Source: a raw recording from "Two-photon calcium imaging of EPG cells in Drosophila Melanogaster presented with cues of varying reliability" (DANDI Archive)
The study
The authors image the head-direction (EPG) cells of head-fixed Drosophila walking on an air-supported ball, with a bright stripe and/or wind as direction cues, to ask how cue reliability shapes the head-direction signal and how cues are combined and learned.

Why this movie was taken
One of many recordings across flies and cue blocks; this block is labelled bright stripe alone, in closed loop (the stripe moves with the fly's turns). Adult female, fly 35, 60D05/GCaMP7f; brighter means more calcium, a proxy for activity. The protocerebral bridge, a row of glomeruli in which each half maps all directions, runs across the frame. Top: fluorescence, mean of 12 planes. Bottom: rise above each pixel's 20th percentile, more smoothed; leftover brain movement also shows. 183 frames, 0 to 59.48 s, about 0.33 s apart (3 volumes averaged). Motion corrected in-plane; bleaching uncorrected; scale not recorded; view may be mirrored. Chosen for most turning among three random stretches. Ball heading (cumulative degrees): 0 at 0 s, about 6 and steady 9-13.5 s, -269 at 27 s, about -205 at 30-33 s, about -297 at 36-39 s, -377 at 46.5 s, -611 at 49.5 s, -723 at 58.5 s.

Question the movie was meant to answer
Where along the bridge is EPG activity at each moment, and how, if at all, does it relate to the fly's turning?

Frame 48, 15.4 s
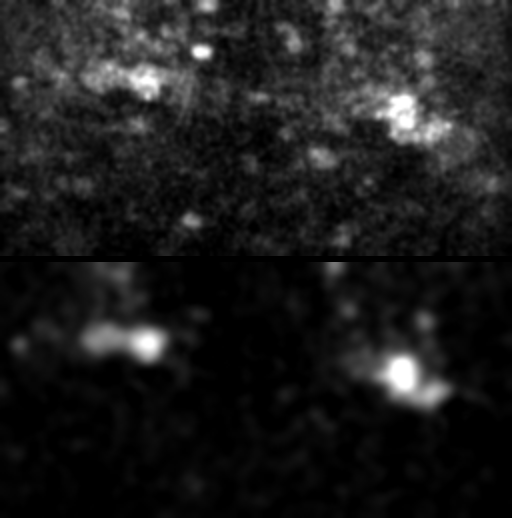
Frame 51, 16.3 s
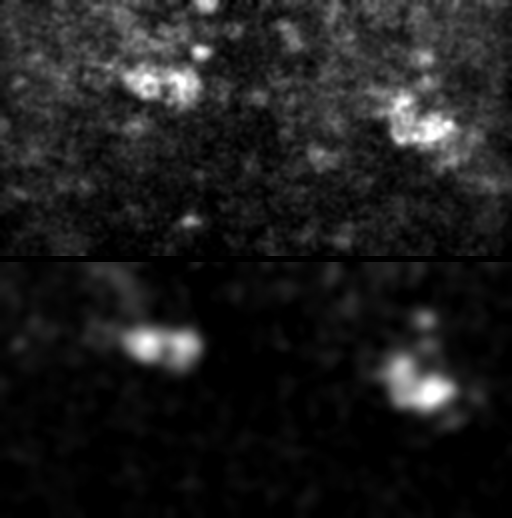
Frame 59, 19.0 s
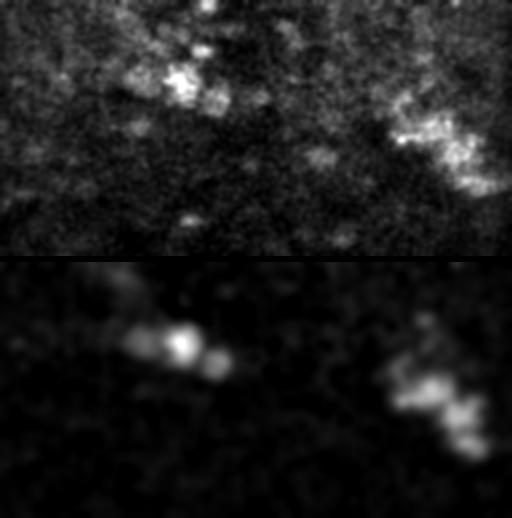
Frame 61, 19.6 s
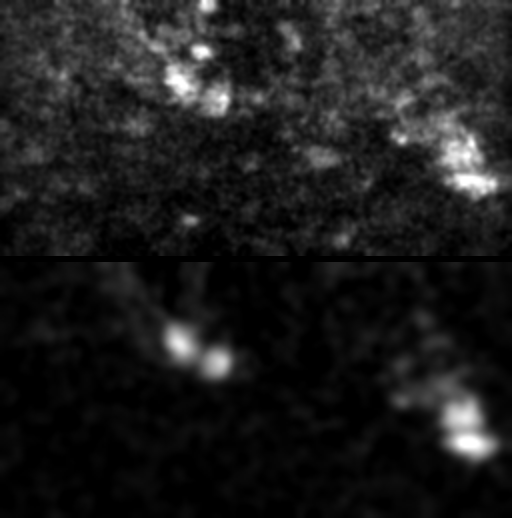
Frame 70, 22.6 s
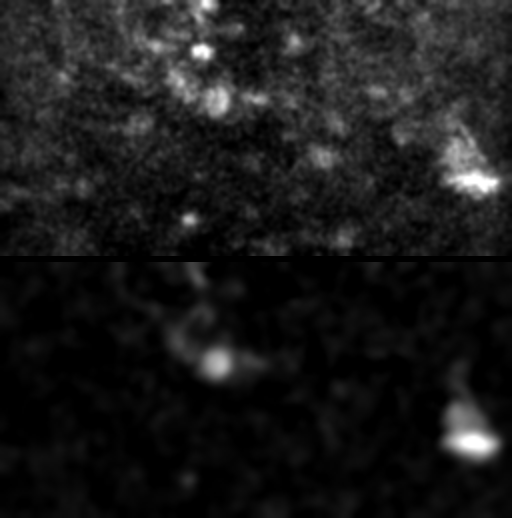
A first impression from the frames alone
After a long lag, the jump lands on the same glomeruli used one lap earlier at the same heading. Seen: at 46.7 s the main sites (one mid-half glomerulus on one side, a lateral-to-middle pair on the other) closely match the pattern at 15.0 s. Ball heading is -18 at 15 s and -377 at 46.5 s, the same direction within a couple of degrees one turn later. In between, the bump sat for many seconds at the outermost and medial glomeruli. Inference: the jump is a return to a stored stripe-to-bump pairing, probably through visual ring-neuron input, rather than an arbitrary new offset. Angular integration alone would not readily correct so large a lag in one step. The notes proposed stripe pull but did not make this same-heading comparison.

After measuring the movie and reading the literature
Fly compass jump only half matches earlier lap
In one complete jump in one fly, the brain's compass relit the spot it had used at about the same heading 32 seconds earlier, but an equally strong second spot lit up with it, and at the next return to that heading the old spot only glowed weakly before the clip ended.

What could not be tested comes first: stripe position at full rate and a darkness recording were unavailable, so visual recall is a guess, not a finding. One jump in one fly lands on the old site; the second return to that heading mostly fails.

The jump is real. Fluorescence along the bridge, reduced to glomeruli, leaves its old sites between frames 143 and 144. One new peak lies at wedge 2.26, against 2.45 at 15.0 s, about 9 degrees apart, with a frame-to-frame spread of about half a wedge. My earlier figure of 2 degrees was biased and is withdrawn. An off-bridge patch moved no more than 0.2 px.

The match is half of the picture. An equally strong second bump, dark at 15.0 s, appears in both halves. The whole pattern correlates 0.40 with 15.0 s and 0.76 with 59.2 s. Of the five two-bump frames, the mid bump lies within the lap-one range for its heading in three and the extra bump in none. The mid bump then moves on with the turn and the other fades.

The long lag is partly a distorted map. At headings 64-77 and 109-115 the offset recurs on lap two, and lap one predicts 5 of 9 lap-two samples within 25 degrees. Four miss by 55-168, offsets near 24-28 differ between laps, and shifting the map by up to 40 degrees predicts as well or nearly so. At 58.5 s the main bump is 137 degrees off; the old site only begins to rise.

Elsewhere, same-heading return is above its comparison in 2 of 4 testable movies and below it in 2, including fly 34 with the stripe alone. Sustained two-bump states occur in 1 of 5, and only 1 of 7 other detected jumps had one.

Averaging 12 planes and 3 volumes could blend a fast sequence into two bumps in a frame, less easily five frames in which the second site rises. The excerpt ends just as the second case begins.

My best explanation, at about even odds, is a stripe-influenced compass with an uneven map and a brief competition between two sites. Delayed catch-up and chance remain. A near-constant offset with a bright stripe is in the source paper, and recovery of the offset after darkness in PMC12724720. Only the two-bump transition is not in the passages I read, and frames like it may be dropped by the paper's fit filter.

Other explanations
(1) Delayed catch-up with a fast turn (292 degrees from 45 to 49.5 s), no recall needed. SEEN FOR: heading is known only every 1.5 s; the mid bump moves the right way and lags in 2 of 5 frames. AGAINST: one-frame onset at distant sites, both held about 1.5 s, no sweep at 0.33 s resolution. About 0.25.
(2) Chance landing or a new offset. FOR: chance about 0.13 per peak-pair by a check, 0.25 for a uniform ring; only one full event; second return mostly fails. AGAINST: later samples 49.5-55.5 s fit lap 1. About 0.2.
(3) Artefact. Mean of 12 planes, 3 volumes per frame and calcium decay can blend a rapid sequence or slow alternation into two bumps in one frame, less easily in five; the second site rises from frame 144 to 146 in both halves. Motion excluded at 0.2 px. About 0.05.
A cue position behind the fly, where a related paper treats it as unseen (150-210 degrees, PMC9729112), could contribute to the best explanation; stripe azimuth is not given, so this is untested.

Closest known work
Nearest opened: PMC12724720 (passages): most flies keep the same bump-cue offset after 6 min of darkness. Same: a stored cue-to-bump pairing is recovered. Differs: across darkness, not during a bright-stripe lap. Left as new: only a single-event description of two bumps during a jump with one familiar cue.
PMC12321575 (opened, passages): same dataset; near-constant offset in bright stripe, learned visual weights. Differs: no jump event in the text read.
PMC9729112 (opened, passages): plasticity of the map and cue blind zone. Differs: no spontaneous reset in passages read.
PMC5328262 (opened, one passage): model with transitions between mappings. Differs: model and ambiguous stimuli.
PMC13450861 (keyword check only, no match). PMC9584540, PMC11349202, PMC9286743, PMC10060160: openings only. PMC4704792, PMC7753972 not available. Kim et al. 2017 on bump jump versus flow is from memory, unchecked; it may already cover two-site transitions.

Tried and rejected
My own 2-degree match (restricted centroid, replaced). My whole-frame saturation figure of 0.08%, replaced by bridge-region values. One constant offset for the clip (vector strength 0.59). The 46.7 s pattern as a copy of 15.0 s (r 0.40). A purely time-accumulated lag: weakened, because offsets at headings 64-77 and 109-115 recur on lap 2, but not excluded, since offsets near 24-28 differ. Motion as cause. The automatic phase used for other movies is rough: offset strength 0.50 in the main movie, against 0.59 with hand-placed glomeruli. It does flag frames 144-149, which are visible by eye.

